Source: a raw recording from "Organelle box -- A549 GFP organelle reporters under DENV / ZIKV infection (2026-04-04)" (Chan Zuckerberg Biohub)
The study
Live A549 human lung adenocarcinoma cells, each well carrying one GFP-tagged organelle marker, are imaged in 3D every 6 h on a spinning-disk confocal, either uninfected or infected with Dengue or Zika virus. The GOLGA2 line has two wells per condition.

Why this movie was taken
It is one of 18 Zika fields for this marker (wells B3 and B6), part of a systematic collection and not chosen for what it shows. This field is from well B3. Left: GFP-GOLGA2, a Golgi apparatus marker, as a maximum projection that may not span the whole cell depth, reduced in size, gamma 0.7, brightest parts can saturate. Right: label-free phase, one plane. There are five frames, at 0, 6, 12, 18 and 24 h after the first; filming began a few hours after virus was added, dose not given. 0.352 µm per pixel. No channel shows which cells are infected. Cells can move, divide or detach unseen between frames. Contrast is fixed; bleaching, drift and focus are uncorrected. Fields of one well may overlap.

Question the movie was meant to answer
Over 24 h in a Zika-infected well, do the GOLGA2 signal and the cells' appearance in phase change or stay the same, compared with uninfected and Dengue wells?

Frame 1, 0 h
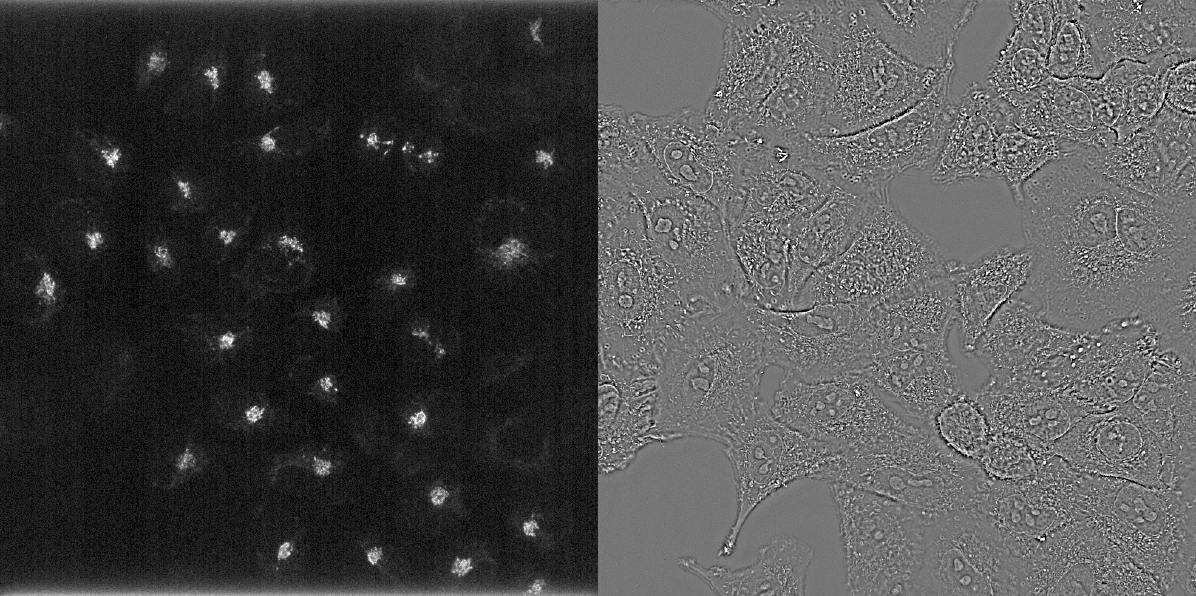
Each of these A549 cells runs a secretory pathway in which GOLGA2 (GM130), a matrix protein on the cis-Golgi, helps tether vesicles arriving from the ER and link stacks into a ribbon. Dynein normally gathers that ribbon along microtubules near the centrosome. Zika depends on the same route: in other work, it replicates on ER membranes, buds into the ER lumen and matures through the Golgi, where furin cleaves prM. The movie therefore asks whether infection alters Golgi organisation or cell health.

At this first time point, a few hours after virus was added, most cells keep a compact, juxtanuclear Golgi with a knotted, ribbon-like texture. What looks like one long string of GOLGA2 fragments lies in two small adjoining cells beside a gap, each with two clusters; they are probably daughters of a recent division still relinking their ribbons. A split pair elsewhere is looser too; uninfected A549 cells vary as well, so it cannot be assigned to virus. A large, apparently binucleate cell carries one of the broadest Golgi. Faint perinuclear haze may be tagged protein in the ER or cytosol.

The monolayer looks healthy, with flat, spread cells, clear nucleoli and open gaps. Two adjoining rounder cells lack an obvious compact Golgi; they may be near division, when Golgi disperse, or simply express little marker. This is a working baseline, not a pre-infection one.

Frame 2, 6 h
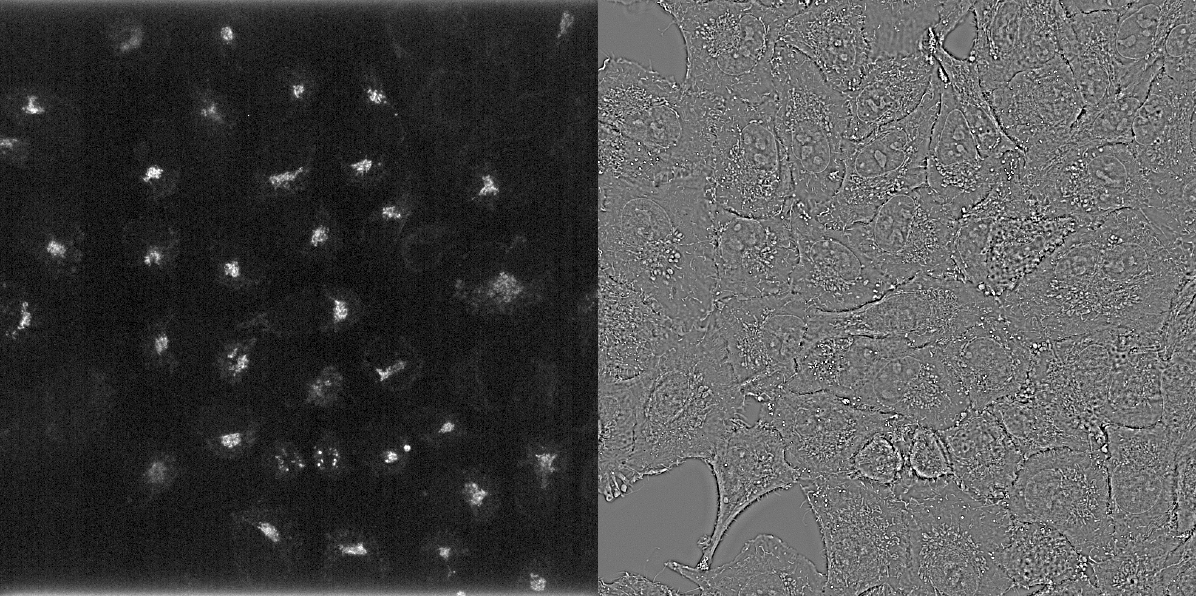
The population is still growing, and most cells keep an intact secretory centre: the monolayer has spread or divided into nearly all its central gaps, and most GOLGA2 still sits in compact juxtanuclear ribbons. Two small, rounded neighbours look like daughters late in division, each carrying separate GOLGA2 puncta in two groups. In other mammalian cells, CDK1 phosphorylation of GOLGA2 blocks its binding to p115 and helps disperse the Golgi in mitosis; phosphatases reverse this at exit, so these fragments are probably about to re-fuse. This fragmentation need not be viral.

Other Golgi are less easily explained. The large binucleate cell's Golgi has become broader and dimmer, with an outlying patch, and a flat neighbour carries diffuse, hazy signal. Early viral remodelling, stress, Golgi lying out of focus or normal variation could do this. A few cells look coarsely granular in phase, perhaps vesicle-rich, but nothing shows widespread death. Six-hour gaps prevent matching most cells with confidence.

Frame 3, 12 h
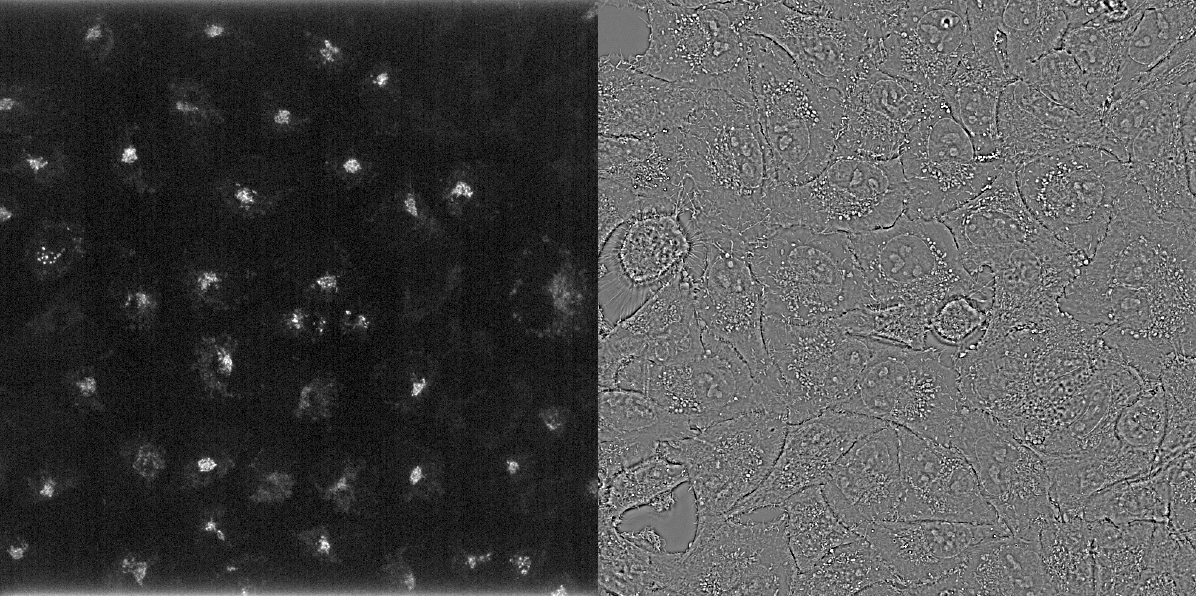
The culture keeps cycling and filling its gaps, while a minority of cells now hold looser Golgi. Most cells still gather GOLGA2 into compact juxtanuclear ribbons, so there is no population-wide collapse.

One large cell has rounded up with radiating retraction fibres and scattered GOLGA2 puncta, which fits mitotic entry better than death. A smaller round cell beside an angular, spreading one also carries puncta; they may be daughters leaving division at different speeds. The rounded pair from 6 h is no longer evident, so those cells have probably flattened and rebuilt their Golgi. At the very edge of the field, a cut-off refractile clump has appeared and may be the first dying cell or drifting debris.

Flat, non-rounded cells with dim, net-like GOLGA2 seem somewhat more common, and one keeps a bright ribbon inside a reticular halo. The net lies over granule-rich cytoplasm beside the nucleus in several of them. The probable binucleate cell's Golgi looks more spread still. Mitosis does not readily explain these; weakened ribbon linking, marker in the ER or viral remodelling could, but so could expression or focus differences. Coarsely vesicular cytoplasm persists in a few cells without becoming widespread, so infection remains unproven.

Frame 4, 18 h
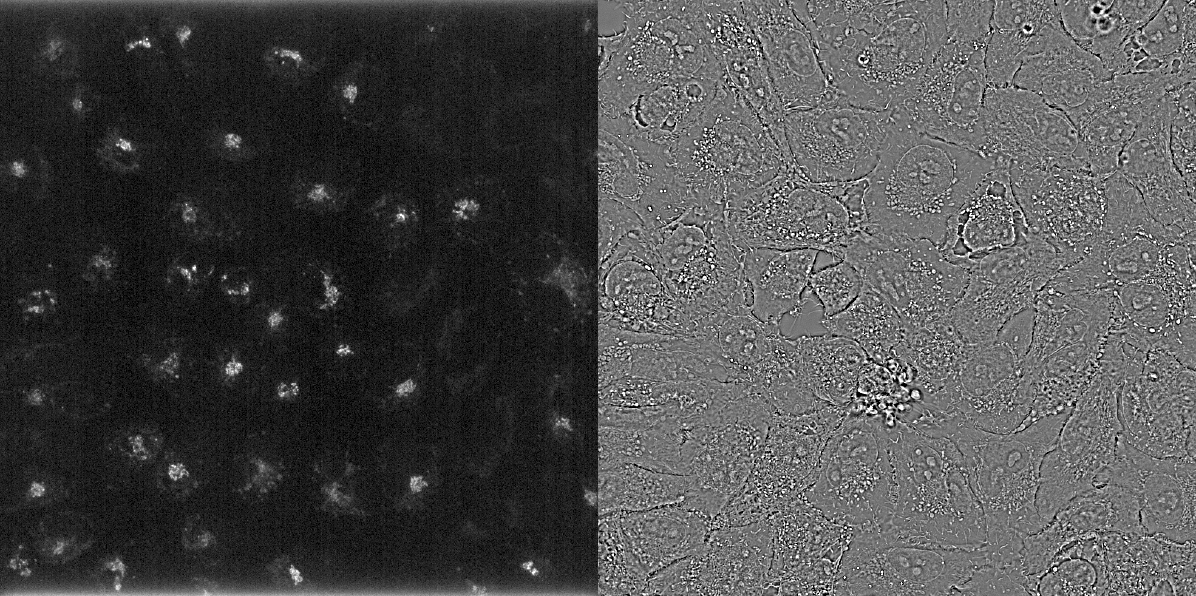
The monolayer now loses at least one cell, while most neighbours keep their secretory centres. A cluster of bright, refractile blebs has appeared among flat cells, most likely a cell broken up by apoptosis, and smaller refractile bodies lie over a cell at the edge of the field. Virus, a failed division or ordinary turnover could have killed it; this does not make a population-wide cytopathic effect. Two other cells have contracted, with thick edges, but both keep GOLGA2 mainly in one small clump, so retraction or stress fits better than mitosis.

The strongly rounded cell of 12 h is no longer seen. It may have divided or re-flattened, since a cell near its site holds short, curved Golgi pieces, but it lay close to the field's edge and could have moved out. Two small, angular neighbours further in carry GOLGA2 in short pieces curving around the nucleus, as expected of daughters whose Golgi fragments have clustered but not yet relinked into one ribbon, though their parent cannot be traced.

Several flat cells still hold loose, dim or reticular GOLGA2, and the binucleate cell's Golgi stays diffuse. Compact Golgi still predominate, though some look duller, which bleaching or focus could explain. Coarse granules are now clearly more common in phase, suggesting more vesicles or lipid droplets, but not specifically infection.

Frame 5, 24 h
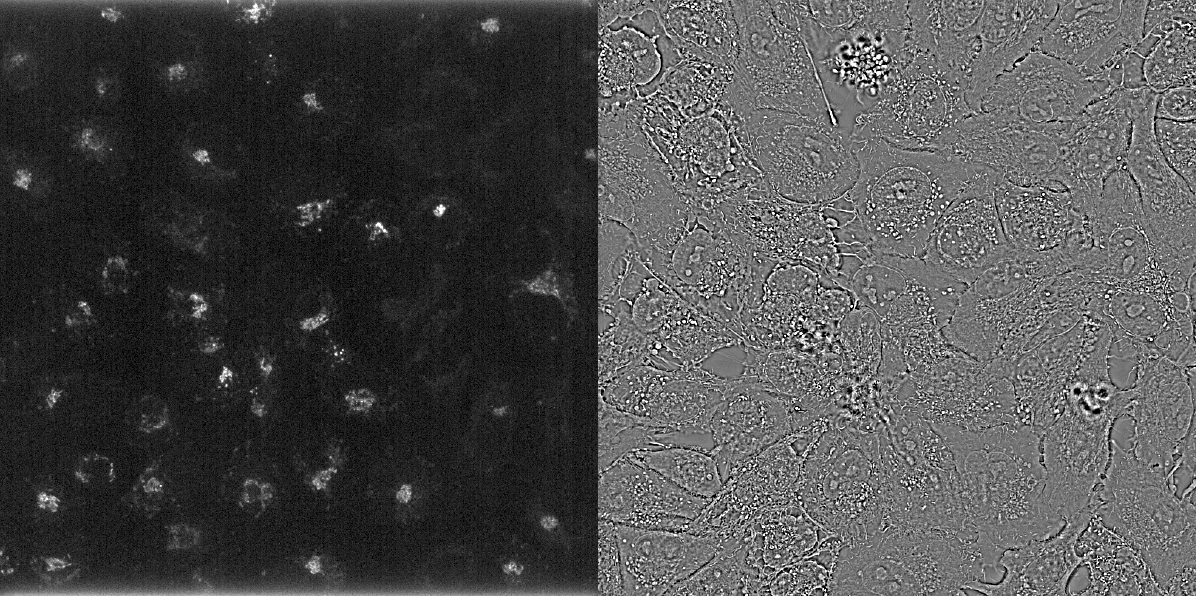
Cell loss continues while the surviving cells reorganise their secretory centres, without a population-wide collapse. Fresh refractile clusters beside a gap and among the flat cells suggest further apoptotic deaths; the central clusters may partly be debris from the cell lost by 18 h. GOLGA2 puncta near the new cluster at the gap could be remnants of its Golgi. The contracted cell of 18 h has most likely re-spread rather than divided, because a single flat, granule-rich cell with a gathered Golgi now sits between the same two neighbours. Near a corner of the field, however, at least two cells have retracted behind thick edges while keeping clustered Golgi, so they look stressed or loosening rather than mitotic. Coarse granules have increased again.

Several flat cells now hold GOLGA2 in rings or loops, and one has only scattered puncta without obvious rounding. In the clearest cases the loop encircles granule-rich cytoplasm beside the nucleus rather than the nucleus itself. In astrocytoma cells, Zika condenses the ER into a doughnut-shaped viral factory beside the nucleus within a microtubule cage, with Golgi at its core and around it (PMC8699624), which could give such loops. Enlarged or post-mitotic cells could produce similar rings. The probable binucleate cell's Golgi has become brighter and more gathered, so its looseness was not steadily worsening. Without an infection marker, a viral cause remains unproven.

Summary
A549 cells normally gather cis-Golgi stacks, marked by GOLGA2, into a juxtanuclear ribbon that receives cargo from the ER. In other work, Zika uses this route for virion maturation. At 0 h most ribbons were compact, and two small adjoining cells held fragments as if just divided. By 6 h the cells had filled most gaps, and two small rounded neighbours with grouped puncta looked like late-mitotic daughters. At 12 h a large rounded cell with scattered puncta suggested mitosis, loose, net-like Golgi seemed somewhat more common in flat cells, and a refractile clump appeared at the field's edge. At 18 h two angular neighbours held short Golgi pieces, as if rebuilding ribbons after division, a blebbed cluster suggested an apoptotic death, and two other cells had contracted; one had re-spread by 24 h. By 24 h further refractile clusters and retracted cells indicated more damage, and several flat cells carried GOLGA2 in loops. Many compact Golgi remained. The population thus shifted modestly from uniform, compact Golgi toward more varied forms, alongside division and limited cell loss.

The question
This movie answers partly. Within this field both readouts change: GOLGA2 goes from mostly compact and bright to more often dim, reticular or ring-like at 12–24 h, typical Golgi brightness falling by about a third, and phase shows more coarse granules plus apoptotic-looking clusters, clearest at 18 and 24 h. No general Golgi collapse or widespread cytopathic effect appears. Two uninfected fields from one well also dim over 24 h, by about 16% and 35%, and one contains a ring-shaped Golgi, so neither dimming nor a ring alone marks infection. They show little rise in coarse granules, however, and no large refractile clusters, whereas two other Zika fields and one Dengue field do develop clusters. Granules and cell loss therefore separate this field from those controls better than Golgi brightness does. The comparison is small, fields of a well are not independent, and no marker identifies infected cells, so no single cell's change can be assigned to Zika.

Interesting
1. Flat cells at 24 h carry GOLGA2 loops, the clearest encircling granule-rich cytoplasm beside the nucleus. Zika factories with Golgi around them have this layout in astrocytoma cells (PMC8699624), but cells could also be enlarged or recently divided, and one uninfected cell has a similar ring. The shape is fairly clear; a viral cause is a guess. Test by staining NS3 or dsRNA, centrosomes and microtubules, and scoring rings blind against uninfected wells.

2. The probable binucleate cell's Golgi spreads and dims from 0 to 18 h, then is brighter and more gathered at 24 h. Loosening may be reversible, perhaps reflecting two merged Golgi or moving centrosomes. Confidence is moderate, because six-hour gaps and focus limit tracking. Test with frequent 3D imaging of binucleate cells with labelled centrosomes, with and without virus.

3. Some flat cells, especially on the binucleate cell's side of the field, show little GOLGA2 although phase shows them present throughout. An uninfected field contains similar dim cells, so uneven tagging or expression is more likely than infection, and would bias Golgi counts; focus or illumination could contribute. Test with anti-GOLGA2 antibody, a second Golgi marker and flow cytometry.

